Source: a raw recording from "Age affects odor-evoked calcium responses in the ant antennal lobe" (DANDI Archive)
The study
The authors image calcium in the antennal lobe of living clonal raider ants (Ooceraea biroi) given general odorants, alarm pheromones or paraffin oil solvent, at 3% or 48%. They ask whether odour coding differs between young, nurse-like ants (about two weeks old) and older, forager-like ants (about two months old).

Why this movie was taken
It is one trial of many, not chosen for what it shows: a 20-day-old worker in the young group, given 48% ethylpyrazine, a general odorant, triggered from 2.4 to 7.4 s. GCaMP6s in Orco-positive olfactory sensory neurons reports calcium in their axons in the glomeruli. Two-photon, right antennal lobe; up is lateral, right is anterior, though the picture may be rotated or mirrored. Top row: mean of 4 planes 25-70 µm deep; bottom: 4 planes 85-130 µm deep; other glomeruli are missed. Left: fluorescence, contrast set separately per row. Right: dF/F against the first 3 volumes (dark grey none, brighter a rise, black a fall). 40 volumes, 1.21 s apart, 0 to 47.18 s; 0.385 µm per pixel. Aligned in x and y only; depth shifts can cause flicker or mottling, and bleaching slow dimming.

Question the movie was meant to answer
Does calcium in the glomeruli change with the odour, and if so where, when and in which direction?

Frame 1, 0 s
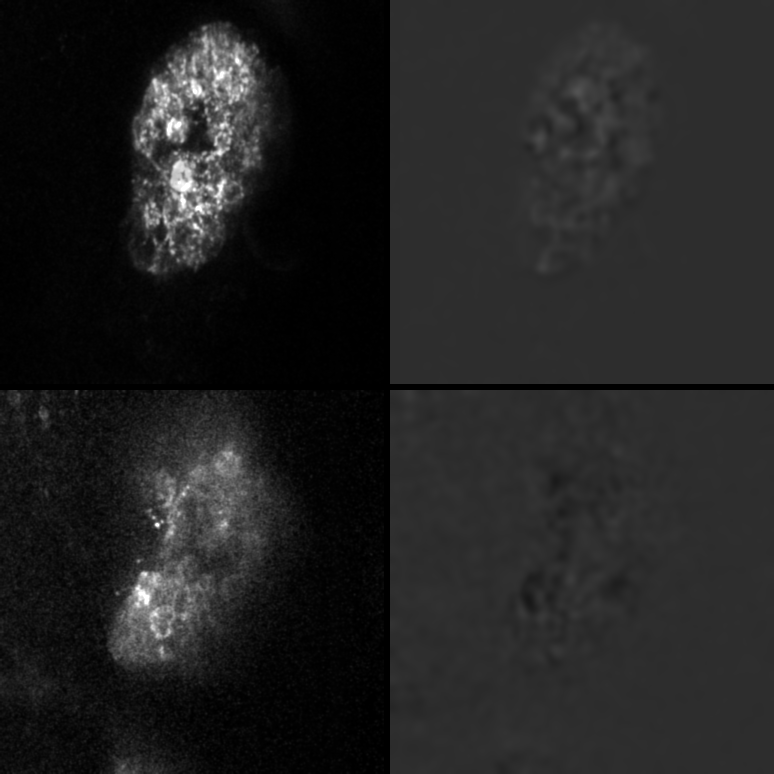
The antennal lobe is the ant's first olfactory relay, and here it is at rest, before the odour. Olfactory sensory neurons in the antenna send axons into it. In insects generally, neurons sharing an odorant receptor converge on the same glomerulus, where they synapse onto projection neurons and local interneurons; an odour is thus represented by which glomeruli become active. Only the Orco-positive sensory axons carry GCaMP6s, so this movie reports input to the lobe, not its output. Ethylpyrazine should open receptor–Orco channels in tuned neurons, and the resulting spikes would admit calcium at their terminals. The trial tests which glomeruli this recruits, and whether any lose calcium.

In the shallow planes, labelled axons fill the lobe with a dense, granular neuropil, with a few compact, brighter glomeruli near its middle and an unlabelled gap beside them. Deeper, the signal is weaker and patchier, with a ring-like profile that is probably axons lining a glomerulus's rim. Resting brightness may reflect axon density or GCaMP level as much as calcium. The dF/F maps stay close to baseline, with only fine mixed mottling, darkest around the bright deep cluster, as slight tissue movement would produce. No glomerulus shows a distinct calcium response yet.

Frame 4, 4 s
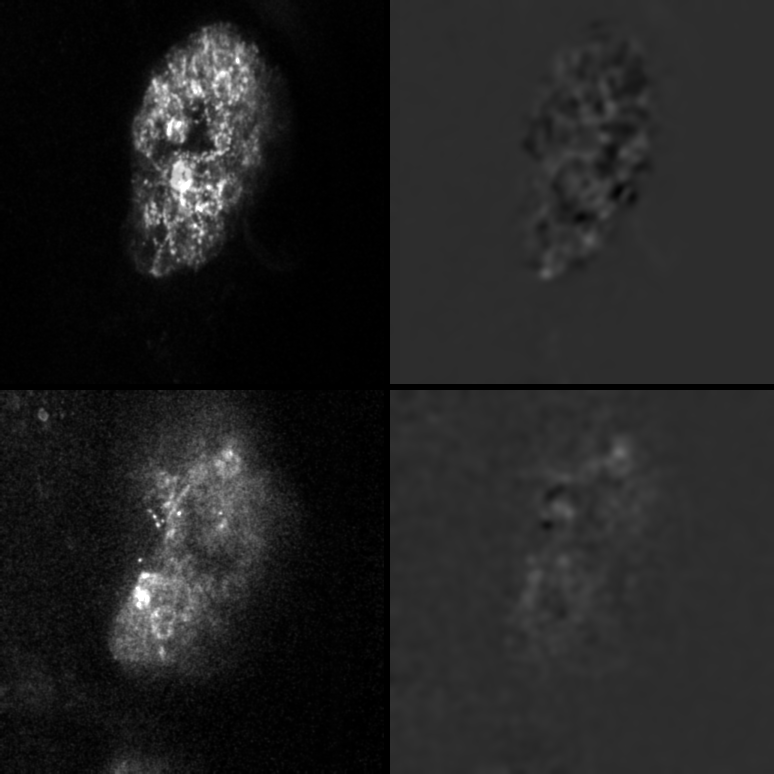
The sensory axons have had at most about a second of odour since the valve was triggered, and they show no clear calcium response yet. A small glomerulus-sized patch at the lateral end of the deep lobe has brightened faintly, with a weaker, diffuse rise around the deep cluster at the opposite end. These could be the first terminals admitting calcium as receptor–Orco channels drive spikes. Depth movement is as likely: another deep spot pairs a rise with adjacent falls, and the shallow neuropil carries fine mixed rises and falls much like those before the odour.

The first three volumes define the baseline, so they sit close to it by construction, and this first independent volume would deviate somewhat even at rest. Odour travel to the antenna and GCaMP6s's slow rise could also delay the signal. A real response should strengthen within the same glomerulus while odour continues; a shift should flicker or reverse.

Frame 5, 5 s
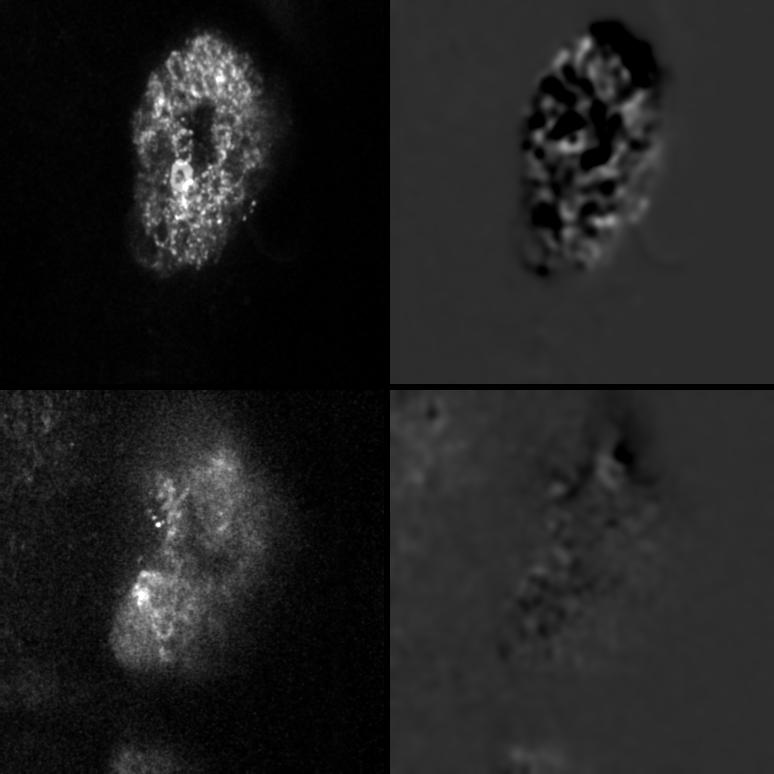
The brain has probably shifted in depth, so the imaging planes now cut different parts of the sensory neuropil, and no odour-evoked calcium rise can be separated from that. The shallow lobe has changed its anatomy as well as its brightness: its lateral tip has dropped out of the section, the unlabelled gap has widened, and a compact bright glomerulus is now cut as a ring with a dim core. Strong falls interleave with rises throughout, and tissue outside the lobe also brightens in the deep planes. Loss of calcium from terminals would not redraw these outlines. The ant may have moved, perhaps reacting to the odour, but one trial cannot show that.

The ring suggests axons concentrated at the glomerular rim, as in honeybees, where sensory terminals occupy the outer cortex.

The lateral deep patch from 4 s has turned into a fall beside a weak rise, and the rise around the deep cluster has broken into mottling; this favours movement over early calcium entry for both. A response could still be hidden.

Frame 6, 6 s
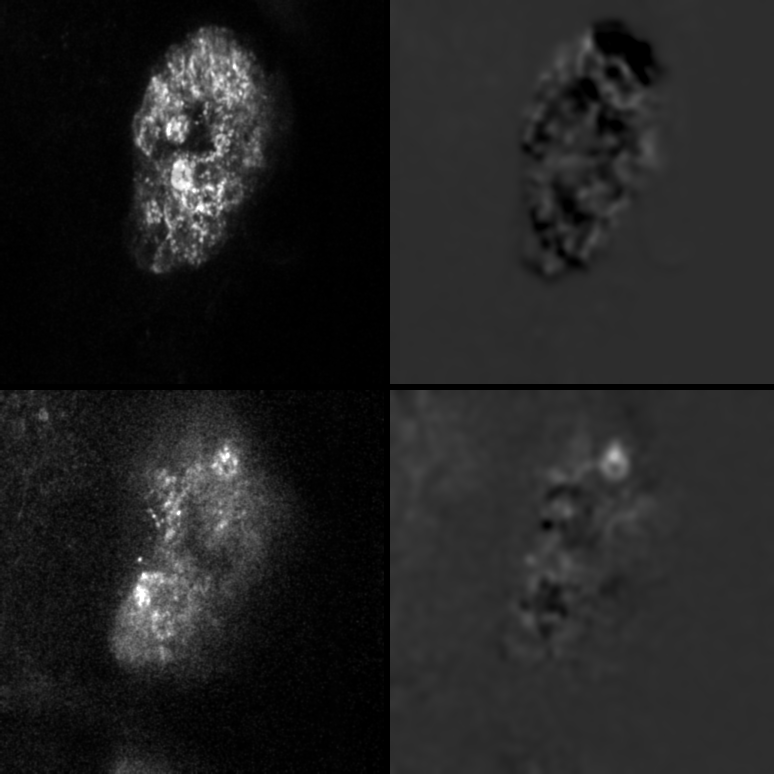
A first odour-driven calcium rise may be starting at the anterior margin of the shallow lobe, where a glomerulus-sized patch is about 13% above baseline, some 3.6 s after the trigger. If so, ethylpyrazine has reached the antenna and spikes in tuned neurons are admitting calcium at their terminals. In a second ethylpyrazine trial of this ant, in which the section stayed steady, the same patch began to rise at the same moment, so the displacement seen here is probably not its cause.

The most conspicuous rise is elsewhere: a glomerulus at the lateral end of the deep lobe stands out as a compact, granular cluster, about 60% above baseline around its rim and in a spot inside. It is the weaker candidate. It brightened and dropped with the section over the last two volumes, and in the steadier trial it did not brighten.

The plane of section has only partly recovered. The shallow ringed glomerulus has filled in and a second compact one has reappeared beside the gap, so their dimming at 5 s was displacement rather than calcium loss. The lateral tip is still missing, so a shallower glomerulus may have been carried into the deep planes. The rest of the lobe shows only mixed mottling, with no broad recruitment.

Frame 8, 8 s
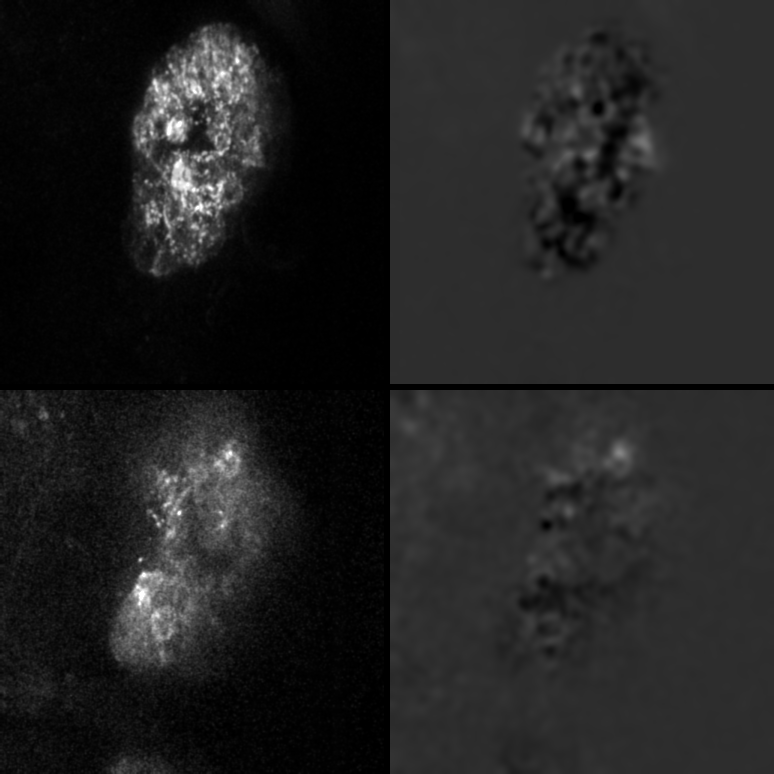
Sensory axons at the anterior margin of the shallow lobe are probably admitting calcium in response to ethylpyrazine. Their rise has grown steadily since 6 s, to nearly 40% about a second after the valve closed, while the shallow section has been settling back toward baseline. The lobe's outline there looks more angular, which could mean newly sectioned tissue, but in a second, steadier ethylpyrazine trial of this ant the same patch climbed at the same times. A patch on the opposite, posterior margin is also just starting to rise here, as it did in that trial. Ethanol raised the anterior glomerulus in this ant too, so its axons are not selective for ethylpyrazine. The delay from the trigger probably includes odour travel and GCaMP6s's slow rise.

The lateral deep glomerulus still carries more signal than at baseline, but it weakens as the shallow lateral tip returns to the section. It did not brighten in the steadier trial, so displacement explains it better than calcium.

Elsewhere, rises and falls remain finely mixed. Falls persist toward the medial end, probably from displacement, so neither broad recruitment nor a clear calcium decrease is evident.

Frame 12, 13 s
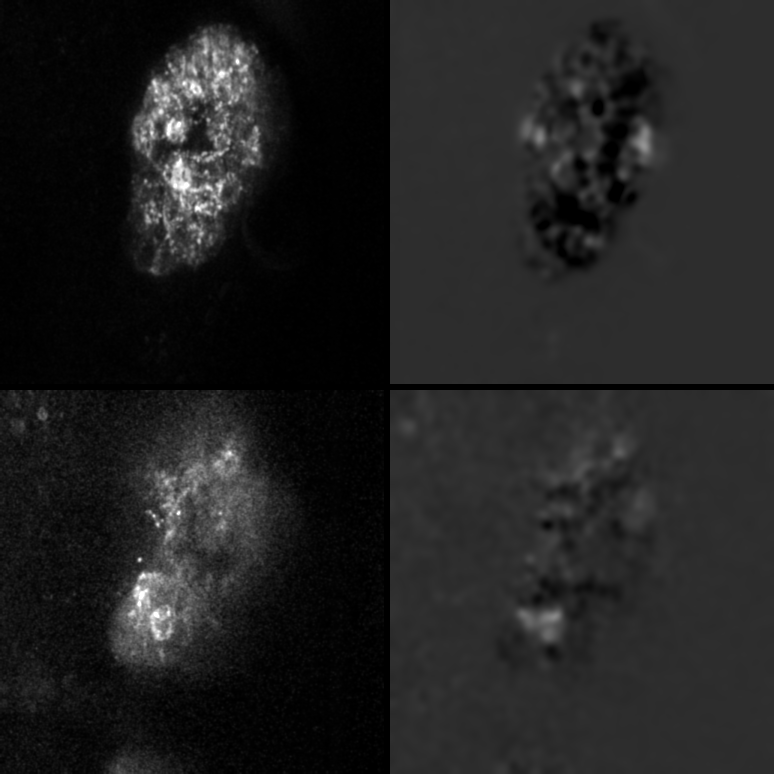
A ring-shaped glomerulus at the medial end of the deep lobe is probably now responding to ethylpyrazine, later than the shallow margins. Its rise emerges by 10 s, over 2 s after the valve closed, and reaches about 35% as the ring sharpens around its dim core and keeps its outline. In a second ethylpyrazine trial of this ant, whose section stayed steady, the same ring was barely visible and then lit up at 10-11 s, so calcium entry is likelier than drift. Ethanol brightened this region sooner and more diffusely. Lingering or slowly delivered odour could explain the delay; a response to odour offset is also possible, since in Drosophila many receptor-axon responses are prolonged or begin after offset [PMC5960692].

The anterior shallow glomerulus climbs to about 50% above baseline and the posterior margin to about 20%, following nearly the same courses as in the second trial. The odour is thus probably represented by a few scattered glomeruli rather than the whole lobe.

The lateral deep glomerulus holds its rise until about 12 s and then weakens, with no match in the second trial. Falls deepen at the shallow lobe's medial end and beside the ring; they also appear in that trial, and slow displacement with some bleaching probably explains them better than reduced firing.

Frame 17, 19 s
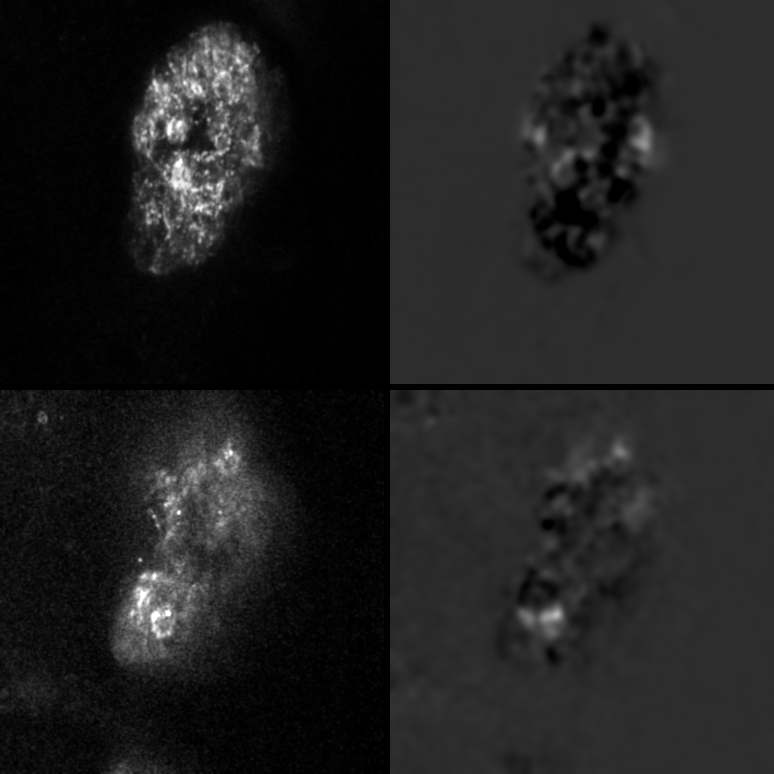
The sensory axons of three glomeruli are probably holding calcium well after the valve closed, instead of switching off with it. Nearly 12 s later the medial ring-shaped glomerulus is still about 45-50% above baseline and the anterior shallow one about 50%, both on a plateau. The posterior margin peaks near 25% at about 18 s and has just begun to fall. GCaMP6s typically clears within seconds once firing stops, so odour lingering at the antenna or prolonged firing is needed. The same three sites stayed raised in this ant's second ethylpyrazine trial, whereas after ethanol they had mostly subsided by now, so a slow indicator alone does not explain the plateau. In Drosophila, some receptor axons also keep raised calcium after a 10 s odour ends [PMC5960692].

Some of the pattern is still displacement. The fall just lateral to the ring deepens and another persists on its medial side. However, the lateral fall deepened steadily in the second trial as well, whether or not the ring was brightening, so it does not account for the rise.

The lateral deep glomerulus dips and recovers, and is bright again at 19 s, a fluctuation unlike the smooth courses of the other three. Shallow medial falls also persist, too patchy for bleaching alone.

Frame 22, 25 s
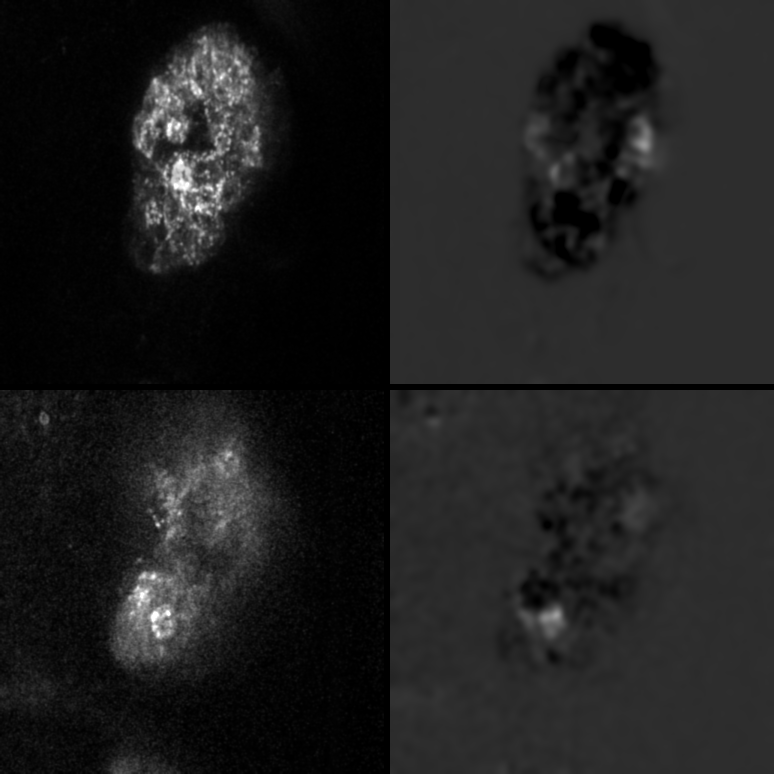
The brain has probably shifted in depth again, abruptly, after several seconds of near stability. Until 24 s the sensory axons keep almost the same pattern of rises and falls; then, within one volume, the lateral deep glomerulus loses its rise, the tip of the shallow lobe falls strongly, and the unlabelled gap opens slightly. The shift is much smaller than at 5 s. Terminals pumping out calcium would dim gradually and would not redraw the anatomy, so a sudden silencing of lateral axons is unlikely, and the lateral deep glomerulus's signal looks largely dependent on which plane was cut.

The probable ethylpyrazine responses behave differently. The medial ring-shaped glomerulus dips only slightly, remaining about 40% above baseline nearly 18 s after the valve closed, and the anterior shallow glomerulus does not change. The posterior margin has declined slowly from its peak to within about 10% of baseline, as terminals clearing calcium would. Because the shift affects the lateral lobe most, perhaps as a tilt, the medial ring is partly spared; its signal does not follow the jump as the lateral glomerulus's does.

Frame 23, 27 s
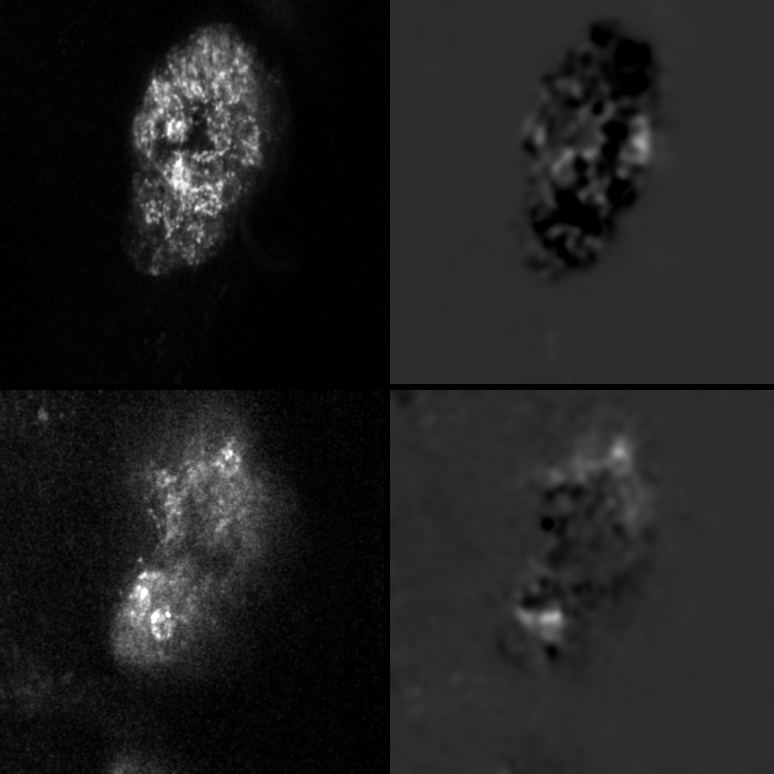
The lobe has probably moved most of the way back, because the lateral deep glomerulus regains its rise within a volume or so while the anatomy around it also reverts. Its axon cluster stands out again, a weaker rise extends along the lobe's lateral deep margin, and the unlabelled gap in the shallow planes narrows. A small labelled profile outside the lobe also changes from a ring to a spot, which calcium in sensory terminals would not cause. Nearly 20 s after the valve closed, a fresh ethylpyrazine response is improbable; spontaneous firing could contribute but would not explain the altered outlines.

Losing and regaining this rise with the section strengthens the view that it mainly reports depth. The return is incomplete: the shallow lateral end still shows strong falls. The medial ring-shaped glomerulus again changes little, about 45% above baseline, and the anterior shallow glomerulus stays near its plateau, consistent with prolonged calcium in their axons. The posterior margin is now back at baseline, the first of the three probable responses to end.

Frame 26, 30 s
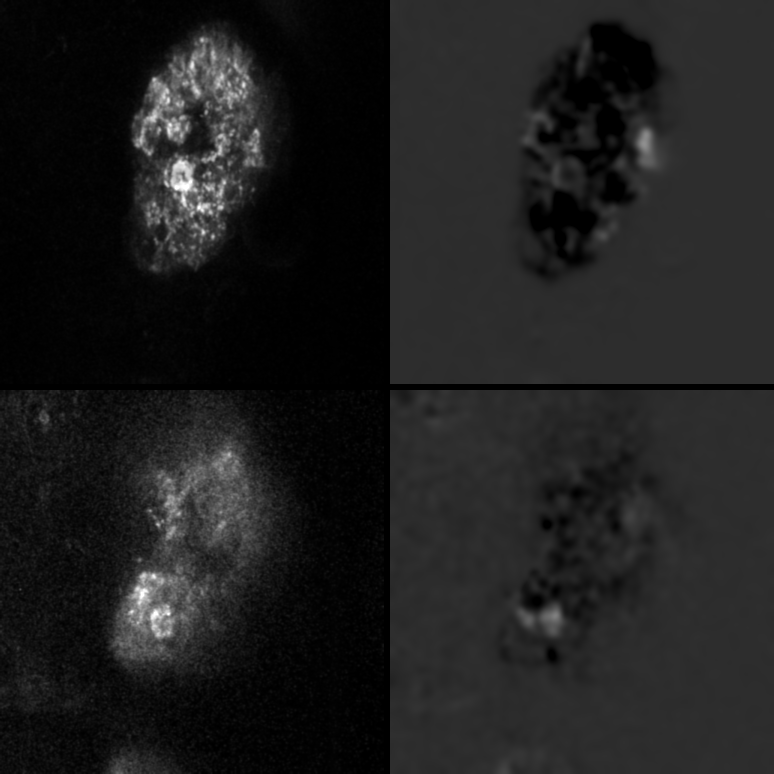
The lobe has probably slipped in depth again, further than at 25 s and partly toward the position it took at 5 s. The lateral deep glomerulus keeps its rise through 28 s, weakens at 29 s and drops to baseline or slightly below by 30 s as its axon cluster blurs. In the last volume the anatomy changes with it: a compact shallow glomerulus is cut as a ring with a dim core, as at 5 s, falls spread across the shallow lateral lobe, and the small profile outside the lobe becomes a ring again. Sensory axons falling silent would not redraw these outlines.

This repeated coupling makes displacement the best explanation for that glomerulus's signal. Muscle contraction or haemolymph pumping may be moving the brain; the movie cannot show which. The medial ring-shaped glomerulus keeps a rise of about 30% and the anterior shallow one about 50%, so the probable ethylpyrazine responses outlast the jump. Part of the ring's dip is probably the changed section, and part may be calcium slowly clearing.

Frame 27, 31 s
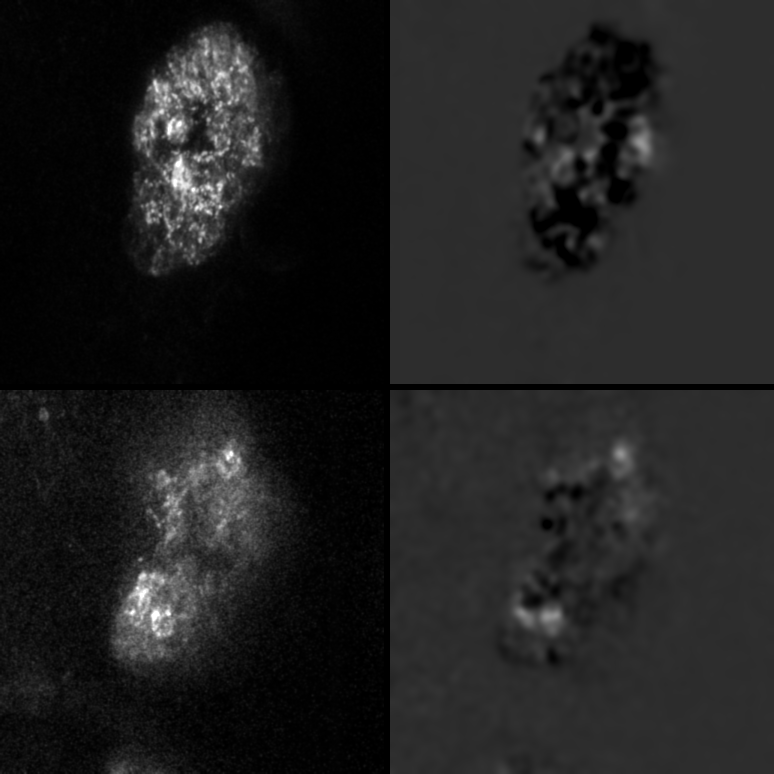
The lobe has probably sprung back in depth within a single volume, ending its third excursion after those at 5 s and 25 s. The lateral deep glomerulus, at or below baseline a volume ago, is again a compact cluster of bright axons with a clear dF/F rise. The anatomy reverts with it: the ringed shallow glomerulus fills in and elongates, the unlabelled gap narrows, and the small profile outside the lobe turns from ring to spot. GCaMP6s can brighten this fast, so speed alone would not exclude a burst of firing; the changed outlines, nearly 24 s after the valve closed, make that unlikely.

The return is again incomplete. Falls ease through the middle of the shallow lobe but stay strong at its lateral and medial ends, so a slower displacement, with some bleaching, probably underlies the quick jumps. The medial ring-shaped glomerulus recovers to nearly 40% above baseline, still below its earlier plateau, and the anterior shallow one is unchanged; both fit a prolonged ethylpyrazine response that is fading slowly in the ring. No new odour-linked signal is evident.

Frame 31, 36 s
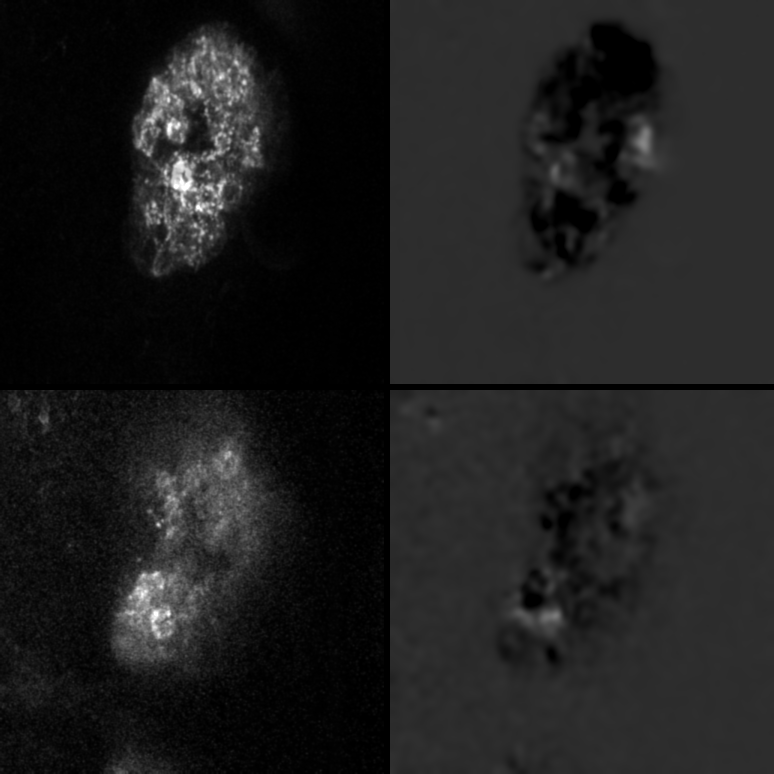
The lobe has probably jumped in depth a fourth time, again within one volume, after about four seconds of near stability. From 31 to 35 s the lateral deep glomerulus holds its rise with little change; at 36 s it drops to about baseline and its axon cluster dims to a faint ring. The shallow lateral end falls strongly together with it, the compact shallow glomerulus is cut more like a ring, and profiles outside the lobe change shape. The section closely resembles that at 25 s. Nearly 29 s after the valve closed, sensory axons falling silent would not explain these outlines.

The last three jumps, at about 25, 30 and 36 s, come 5-6 s apart, perhaps reflecting recurrent muscle contraction or haemolymph pumping, though three events cannot establish a rhythm. The medial ring-shaped glomerulus keeps a weaker rise, about 25%, beside a deepened fall, and the anterior shallow one is still over 40% above baseline. In this ant's second ethylpyrazine trial the anterior rise was just as long, so prolonged calcium is plausible there; in the ring, displacement may now account for part of what remains.

